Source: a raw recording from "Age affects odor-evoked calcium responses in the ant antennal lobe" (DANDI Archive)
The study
The authors image calcium in the antennal lobe of living clonal raider ants (Ooceraea biroi) and ask whether odour coding differs between young, nurse-like ants (about two weeks old) and older, forager-like ants (about two months old). Ants received five general odorants, two alarm pheromones or paraffin oil solvent; odours were at 3% or 48%.

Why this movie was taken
It is one trial of that collection, not chosen for what it shows. A 61-day-old worker received 48% ethylpyrazine, a general odorant, triggered from 2.4 to 7.4 s. GCaMP6s in Orco-positive olfactory sensory neurons reports calcium in their axons in the glomeruli (two-photon). Right antennal lobe; up is lateral, right anterior. Top row: mean of 4 planes 25-70 µm deep; bottom: 4 planes 85-130 µm deep. Left: fluorescence, with separate contrast per row. Right: dF/F against the first 3 volumes (dark grey no change, brighter a rise, black a fall); the third begins about odour trigger. 40 volumes, 1.21 s apart, 0-47.18 s; 0.385 µm per pixel. Only 8 of 33 planes are used, so some glomeruli are missed. Planes are aligned in x and y only: depth shifts can cause flicker or lobe-wide bright and dark mottling, and bleaching slow dimming.

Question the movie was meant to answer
Does calcium in the glomeruli change around the odour presentation in this older ant, and if so where, when and for how long?

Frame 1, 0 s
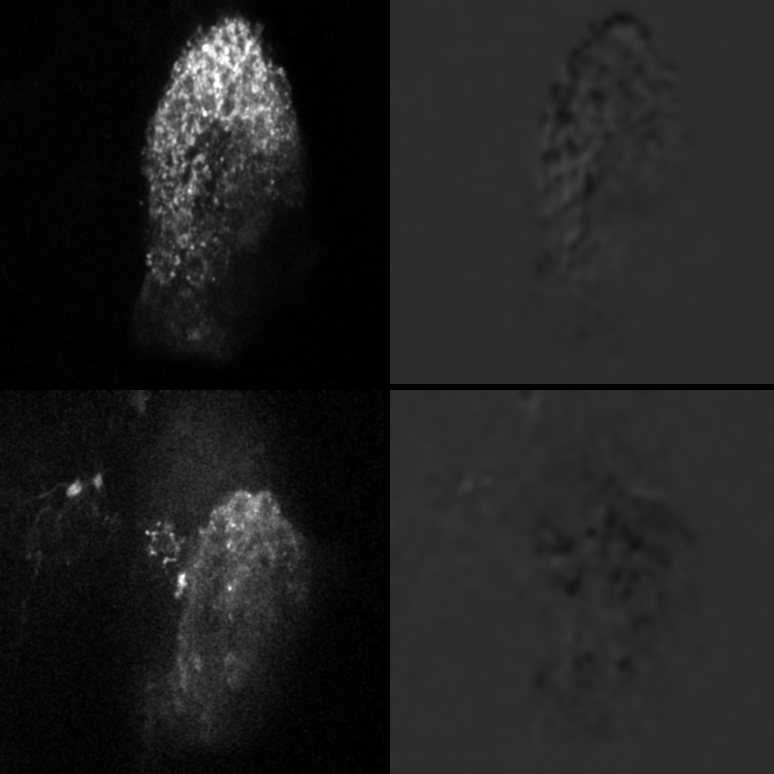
Olfactory sensory neurons of the antenna send their axons into the antennal lobe, where those sharing a receptor typically converge on one glomerulus and synapse onto projection neurons and local interneurons. An odorant that activates a receptor, which works together with the co-receptor Orco, depolarises the neuron; spikes reaching its terminals open calcium channels, and the calcium drives transmitter release. GCaMP6s sits in these Orco-positive axons, so it reports the lobe's input, not its output. Ants have several hundred glomeruli, and odour identity is thought to lie in which of them respond. The trial asks which glomeruli ethylpyrazine recruits in a 61-day-old worker, and for how long.

The lobe is now at rest, about 2.4 s before odour. Resting GCaMP6s already outlines the anatomy: axon terminals pack the superficial lobe densely, most brightly at its lateral end, while the deeper planes show a dimmer core, a separate ring of terminals just posterior to the lobe, probably the rim of a single glomerulus, and labelled fine processes farther posterior. The dF/F maps are nearly flat, with faint dark mottling at both depths that matches no glomerulus and probably reflects slight depth shifts. No glomerulus stands out as active, though tonic firing would be hidden in the baseline.

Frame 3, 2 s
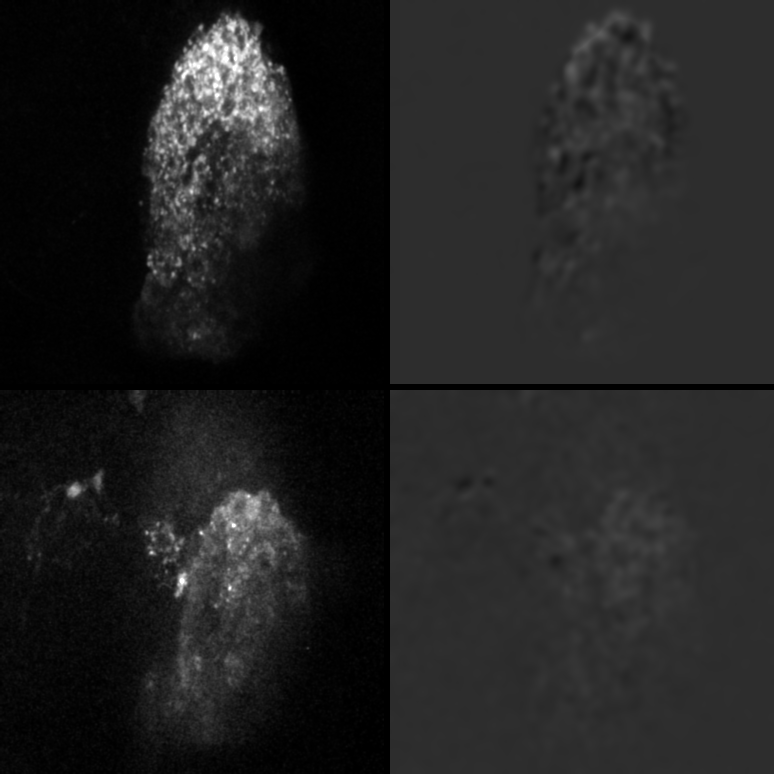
The sensory axons show no clear odour response yet, which is reasonable at the moment of the trigger: ethylpyrazine must still travel to the antenna, enter the sensilla and open receptor-Orco channels before spikes load the terminals with calcium, and GCaMP6s itself adds a lag.

The deeper lateral lobe is slightly brighter than in the two volumes before, but the rise is weak and diffuse, follows no glomerular outline, and is no larger than the earlier dark mottling. The superficial terminals show mixed bright and dark grain, and the labelled processes posterior to the lobe dim slightly, so a small depth shift is the likelier cause than a change in firing. These three volumes also define the baseline, so a dark first volume makes a later one look bright. An early odour response here cannot be excluded; it would be partly absorbed into the baseline. The isolated ring of terminals keeps its resting shape and shows no sustained rise.

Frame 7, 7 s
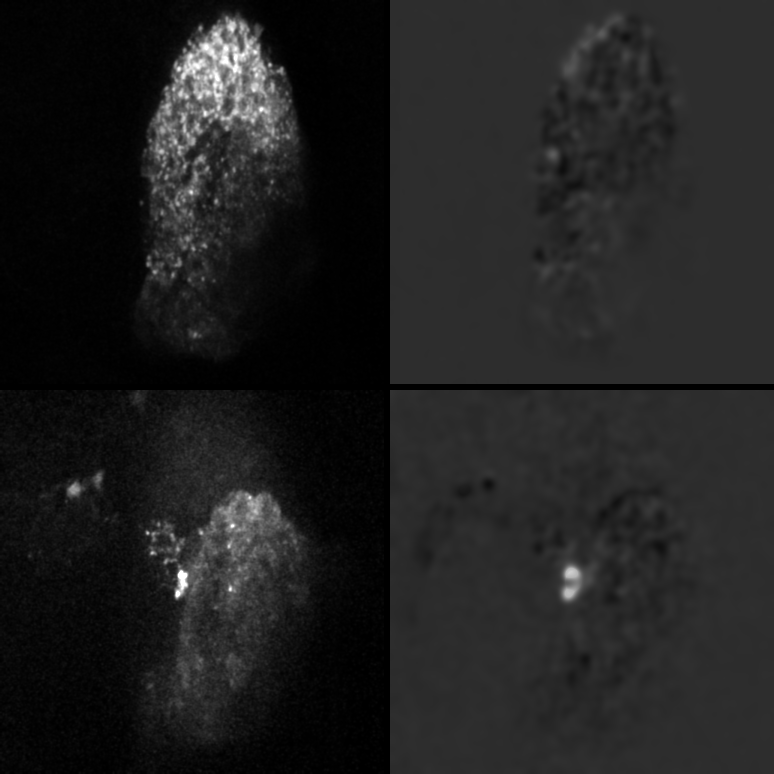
A small group of Orco-positive axon terminals at the posterior edge of the deep lobe, just medial to the isolated ring, now loads with calcium, the trial's first convincing candidate odour response. The terminals begin to rise faintly at about 6 s and brighten steeply by 7 s, near the end of the odour pulse. That lag exceeds transduction alone; slow odour arrival, accumulating spikes and GCaMP6s kinetics probably contribute.

The activity forms two close patches, so one glomerulus or two neighbours could be responding. The weaker gap between them falls roughly on the spot brightest at rest, where a high baseline would shrink dF/F, which favours one.

A depth shift alone fits poorly: the adjacent ring and the deep lobe stay flat or darken slightly. The superficial terminals still show only mottling, so recruitment looks very sparse in these planes. One trial cannot exclude spontaneous firing. The posterior processes keep dimming, perhaps through slow drift out of the planes.

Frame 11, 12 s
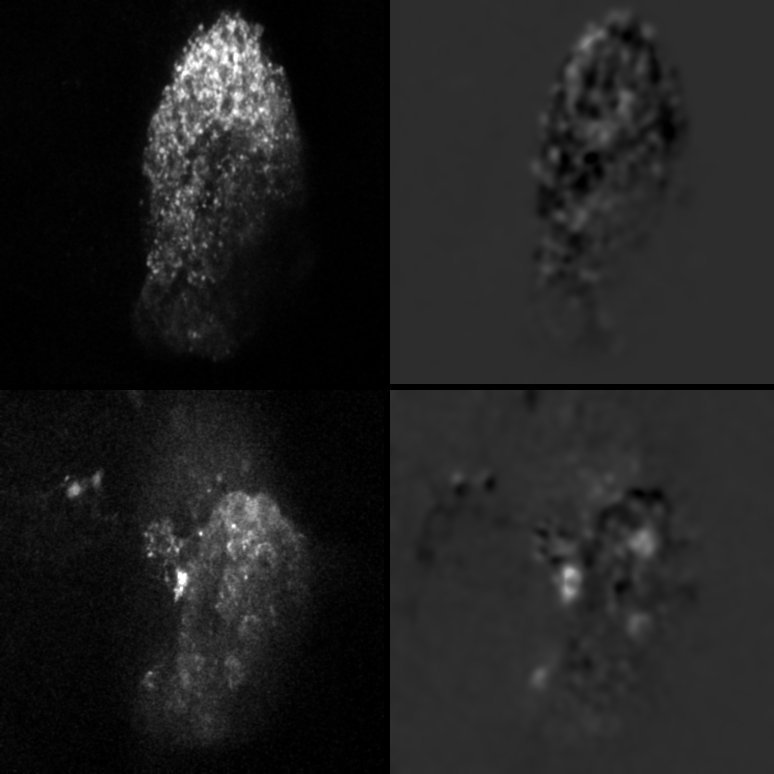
The posterior terminals keep most of their calcium after the odour valve closes at 7.4 s: the signal peaks at about 8.5 s and has lost roughly a quarter of that peak by 12 s. This slow fall probably outlasts simple GCaMP6s decay, so lingering ethylpyrazine or continued receptor firing may still be driving these axons. The two patches run closer together as they fade, in keeping with a single glomerulus, though tissue movement could do the same, and could also cause part of the fading.

Other deep terminals brighten too: a patch in the lateral lobe, faint at 8 s and distinct by 10 s, then from 11 s weaker spots farther medially and at the posteromedial edge. These are less certain, because the deep lobe now reveals ring-like glomerular outlines and its lateral rim darkens, as expected if the brain shifts in depth. Bright-dark mixtures on the isolated ring and posterior processes, and stronger superficial mottling, point the same way. The early lateral patch could still be a slower, weaker response.

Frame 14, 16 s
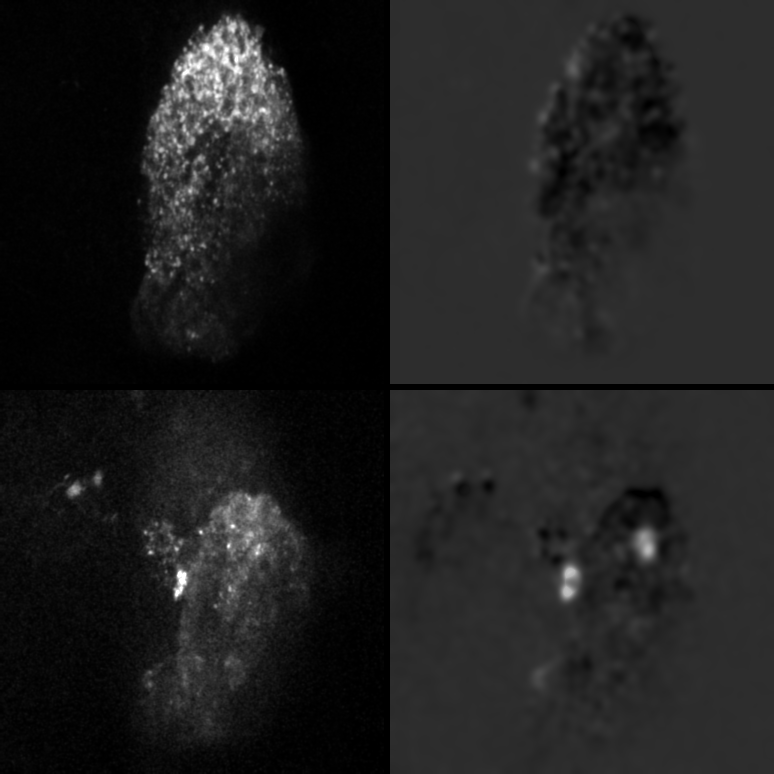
Two groups of sensory terminals in the deep lobe still hold high calcium about 9 s after the valve closed: the posterior pair of patches and the lateral patch. The lateral one strengthens through 15 s and stays bright and compact at 16 s, so it now looks like a second glomerular response, later and slower than the first. Different receptor sensitivity to lingering ethylpyrazine could explain the delay, though delayed spontaneous firing remains possible.

By 16 s the tissue seems to have moved partly back in depth, as the ring-like glomerular outlines fade and the superficial mottling turns into smoother dimming. Both bright sites survive this, whereas the weaker medial spots fade, so those were probably movement. The posterior patches are again strong and distinct, so their fading and convergence at 12 s were probably at least partly movement too, and that convergence no longer supports a single glomerulus. The lateral rim stays dark, so the return is incomplete, and no discrete superficial response emerges.

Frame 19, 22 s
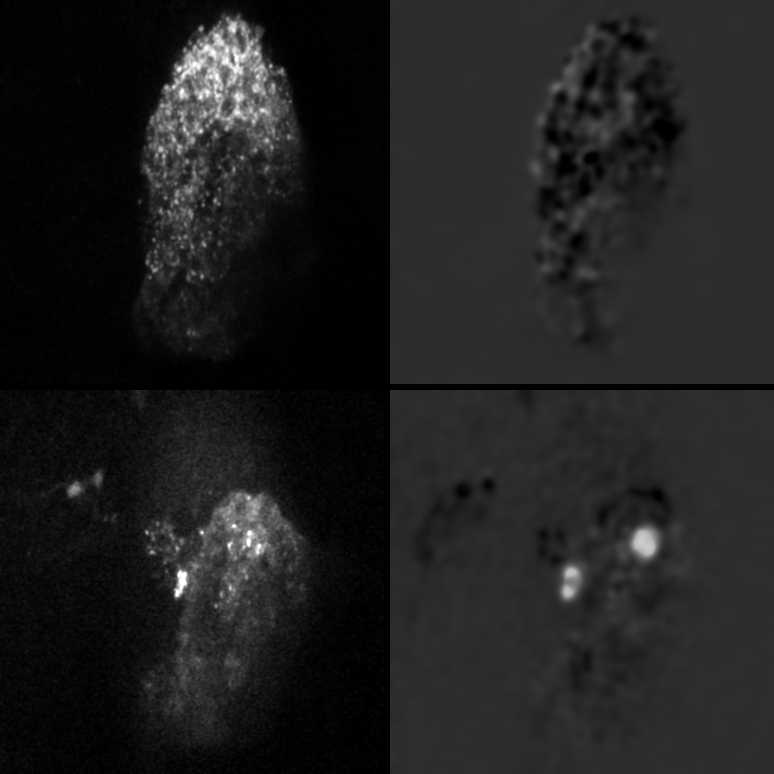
The lateral glomerular site in the deep lobe is still gaining calcium almost 15 s after the valve closed, while the posterior site has only held or slightly declined. Its terminals go from an uneven, elongated patch to a stronger, rounder one by 22 s, and resting-bright puncta there also brighten in the fluorescence. Terminals filling a compact territory fit one glomerulus being recruited.

The opposite trends argue against a shared drift or purely slow GCaMP6s decay. Lingering ethylpyrazine acting on receptors of different sensitivity could explain them; changing presynaptic inhibition from local interneurons, known in flies, is another guess, and spontaneous firing remains possible.

Depth movement continues: the superficial mottling returns by 17 s, so the smoothing at 16 s was brief. Weak medial patches flicker with it, and the dark lateral rim eases at 22 s, so movement may exaggerate the latest step, but not the whole rise. No discrete superficial response appears.

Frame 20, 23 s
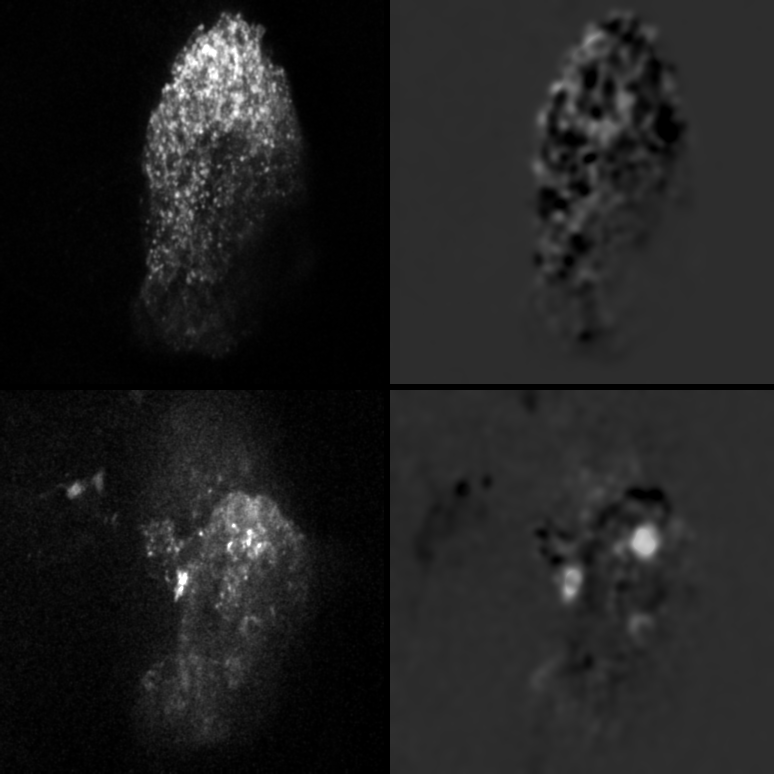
The lateral glomerular site holds its high calcium about 16 s after the valve closed, while the brain apparently shifts in depth again. Within one volume the deep lobe's lateral rim darkens, ring-like glomerular outlines reappear in the fluorescence, and the superficial mottling coarsens, the same combination seen around 12 s. The lateral patch stays as bright, round and compact as at 22 s, which weakens the idea that movement exaggerated its last step. It is no longer clearly rising, so the terminals may be nearing a plateau.

The posterior site dims and its two patches draw together, again as at 12 s. Terminals partly leaving the imaged planes would explain this better than a sudden fall in firing, though some real decline may be mixed in. A faint crescent appears farther medially, along one of the re-emerging outlines. It is probably glomerular structure moving into view rather than a third recruited glomerulus, unless it persists when the tissue returns.

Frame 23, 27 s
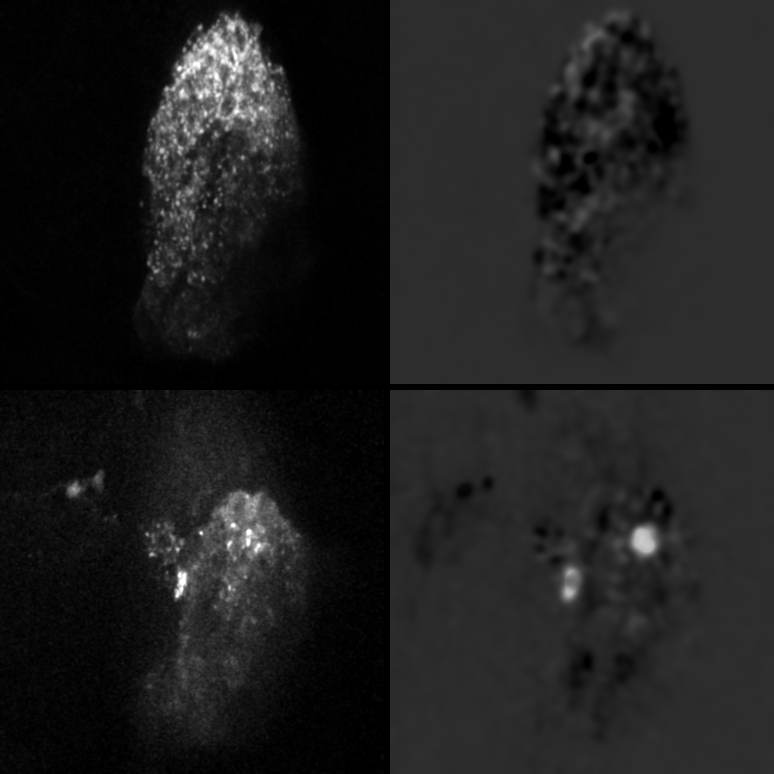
The lateral glomerular site keeps its calcium on a plateau almost 20 s after the valve closed. Its terminals stay about equally bright and compact through a depth excursion that looks largest around 23-24 s and then reverses. Such steadiness probably needs continuing calcium entry, because GCaMP6s decay alone should have dimmed the patch by now. Lingering odorant or prolonged receptor firing are the likeliest guesses, with sustained spontaneous firing not excluded.

As the tissue returns, the posterior site separates again into two patches, which supports movement as the cause of their convergence. Only the medial patch regains brightness; the lateral one does not, and the site as a whole is a little dimmer than at 23 s. Since the tissue is moving back toward its earlier depth, these axons have probably lost some calcium.

The medial crescent fades by 27 s along with the ring-like outlines, and the dark lateral rim eases, so the crescent was probably glomerular structure moving through the planes, not a third response. New dark spots in the medial deep lobe and smoother, darker superficial mottling suggest that the return is incomplete, perhaps with some bleaching, rather than inhibition. Convincing recruitment remains limited to two deep sites.

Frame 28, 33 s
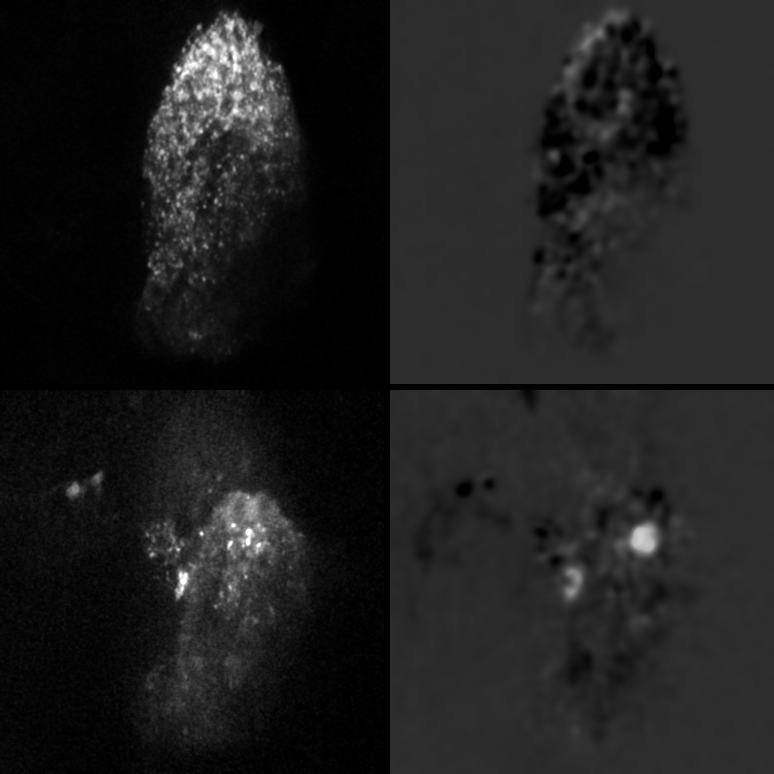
The two recruited glomerular sites now part ways more clearly: the posterior terminals give a falling signal while the lateral ones hold their plateau about 25 s after the valve closed. The posterior signal drops by about a quarter over the interval, most on its posterior side, leaving a dimmer crescent by 33 s. Clearance of calcium would explain a gradual fall better than the abrupt dimming at 23 s, and the dark spots on the isolated ring and the posterior processes change little meanwhile. Yet the superficial terminals' pattern drifts slowly away from its resting arrangement over the same volumes, so part of the fall, and of the crescent's shape, may come from terminals leaving the planes.

The crescent joins the two former patches around the resting-bright spot, which again modestly favours one glomerulus. The lateral patch stays compact. Its receptor neurons may be more sensitive to residual ethylpyrazine, or adapt more slowly, but this trial cannot separate those from prolonged spontaneous firing.

The superficial terminals stay patchily dark, in keeping with drift and bleaching, and no third site appears.

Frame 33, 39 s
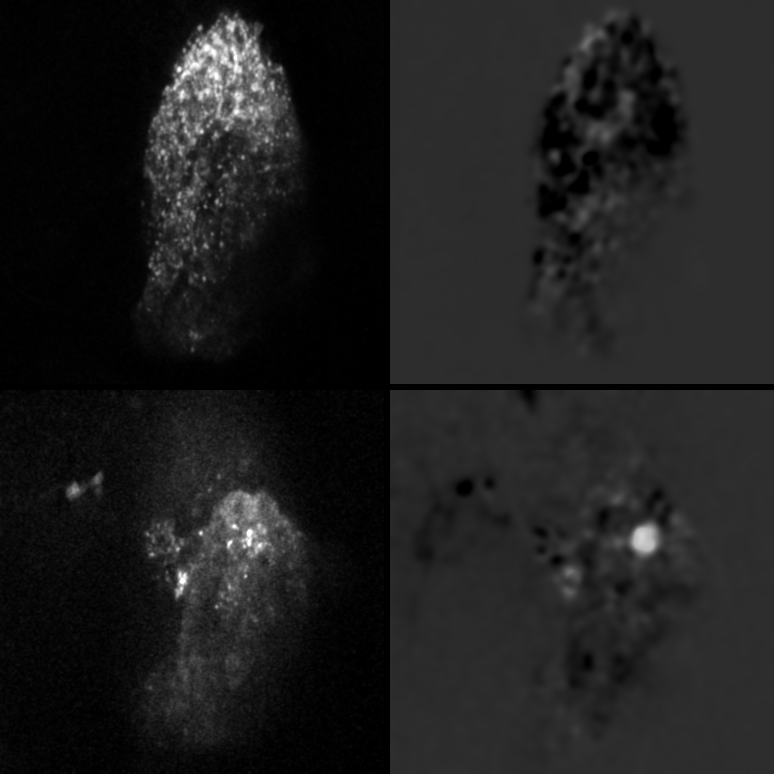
The posterior terminals' signal drops to about a quarter of its peak while the lateral terminals stay loaded with calcium, about 32 s after the valve closed. Posterior dF/F falls mostly between 33 and 36 s, then more slowly, leaving a faint ring around the resting-bright spot. Calcium may be clearing as firing into these axons declines, but the frames cannot establish it: the superficial pattern lies well away from its resting arrangement during the same volumes and the isolated ring is strongly dark-spotted, so some terminals have probably drifted out of the planes. The ring shape fits terminals of one glomerulus around a bright core whose high baseline hides its own change, though it too may reflect a shift.

The lateral patch keeps its size and brightness, as it has since about 22 s. Continuing calcium entry remains the likeliest reason; an indicator near saturation could also mask a modest fall. The contrast between sites rules out uniform bleaching as the cause of the posterior loss, but not a depth shift, which can take one glomerulus out of the planes and leave another in view.

The superficial terminals stay patchily dark, and faint spots around the deep lateral lobe only flicker, so recruitment still looks confined to two sites.

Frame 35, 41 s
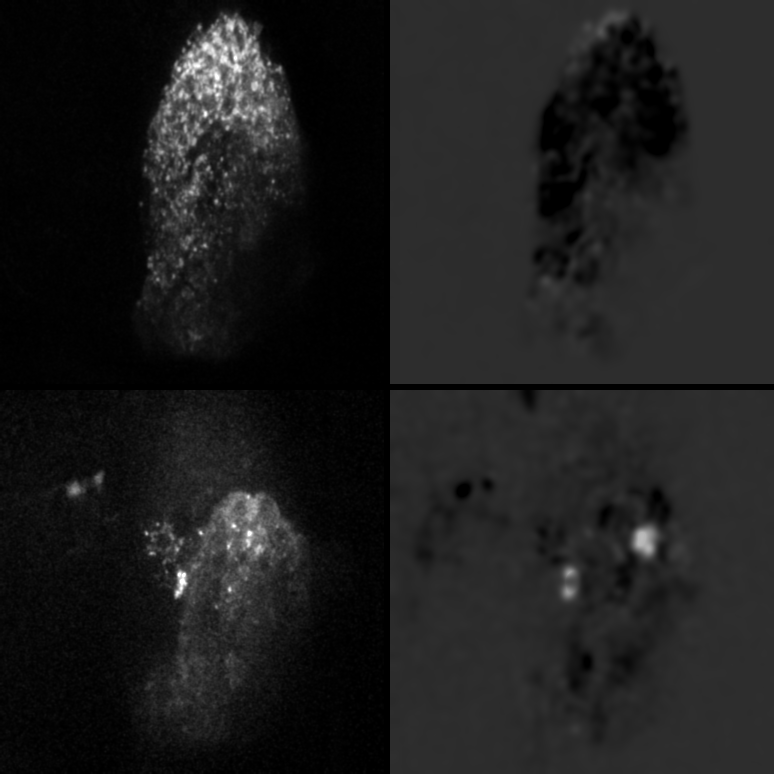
The posterior terminals probably still hold calcium about 34 s after the valve closed, because their two patches reappear within one volume, after only a faint ring at 40 s, and more than double the site's signal. Renewed firing could do this, but other structures change in the same step: the superficial mottling turns into smoother dimming, the isolated ring loses much of its dark spotting, and the medial superficial terminals change pattern. A depth shift back toward the resting planes is therefore the likelier trigger, as at 16 and 27 s, when the same two patches separated. Much of the preceding fade was then probably terminals out of view, although the recovered signal is only about half its early peak, so some calcium has probably been cleared as well.

The lateral terminals stay loaded, but their patch becomes uneven and loses almost a third of its dF/F in the same volume. A different slice through the glomerulus probably explains so sudden a drop, and it suggests that depth had been adding to the plateau seen since about 22 s; some real clearance cannot be excluded. No new site is recruited.

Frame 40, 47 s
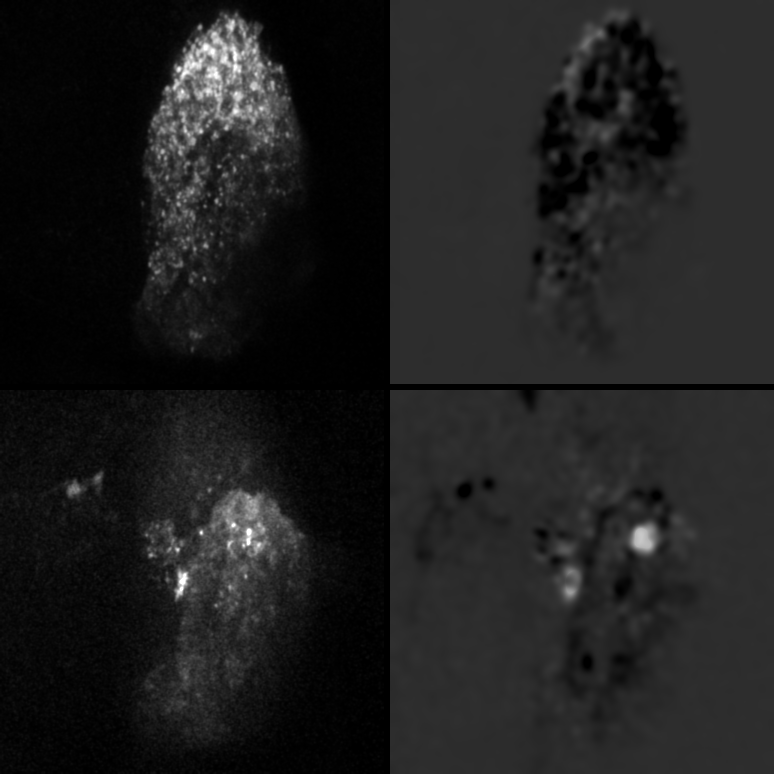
Both recruited glomerular sites still hold calcium when the recording ends, about 40 s after the valve closed. The lateral terminals become more even by 47 s and regain part of their signal, to about four-fifths of the level at 39 s. Because this recovery goes with renewed drift, the drop at 41 s was probably in large part a change of slice, but a slow start of clearance could be hidden beneath it. The posterior terminals stay above baseline at about half their early peak or less, and their two patches merge into a ring, brightest medially, around the resting-bright spot. That again modestly favours one glomerulus.

Another depth shift accompanies this: from about 44 s the dark lateral rim strengthens and superficial mottling returns, then bright-dark mixtures reappear on the isolated ring. The faint brightening there is therefore probably not a third response.

Overall, the trial shows sparse deep recruitment, beginning near 6 s posteriorly and 8-10 s laterally, and persisting without full recovery. Lingering ethylpyrazine or prolonged receptor firing could sustain it, but one trial without a solvent comparison cannot prove an odour cause or reveal an effect of age.

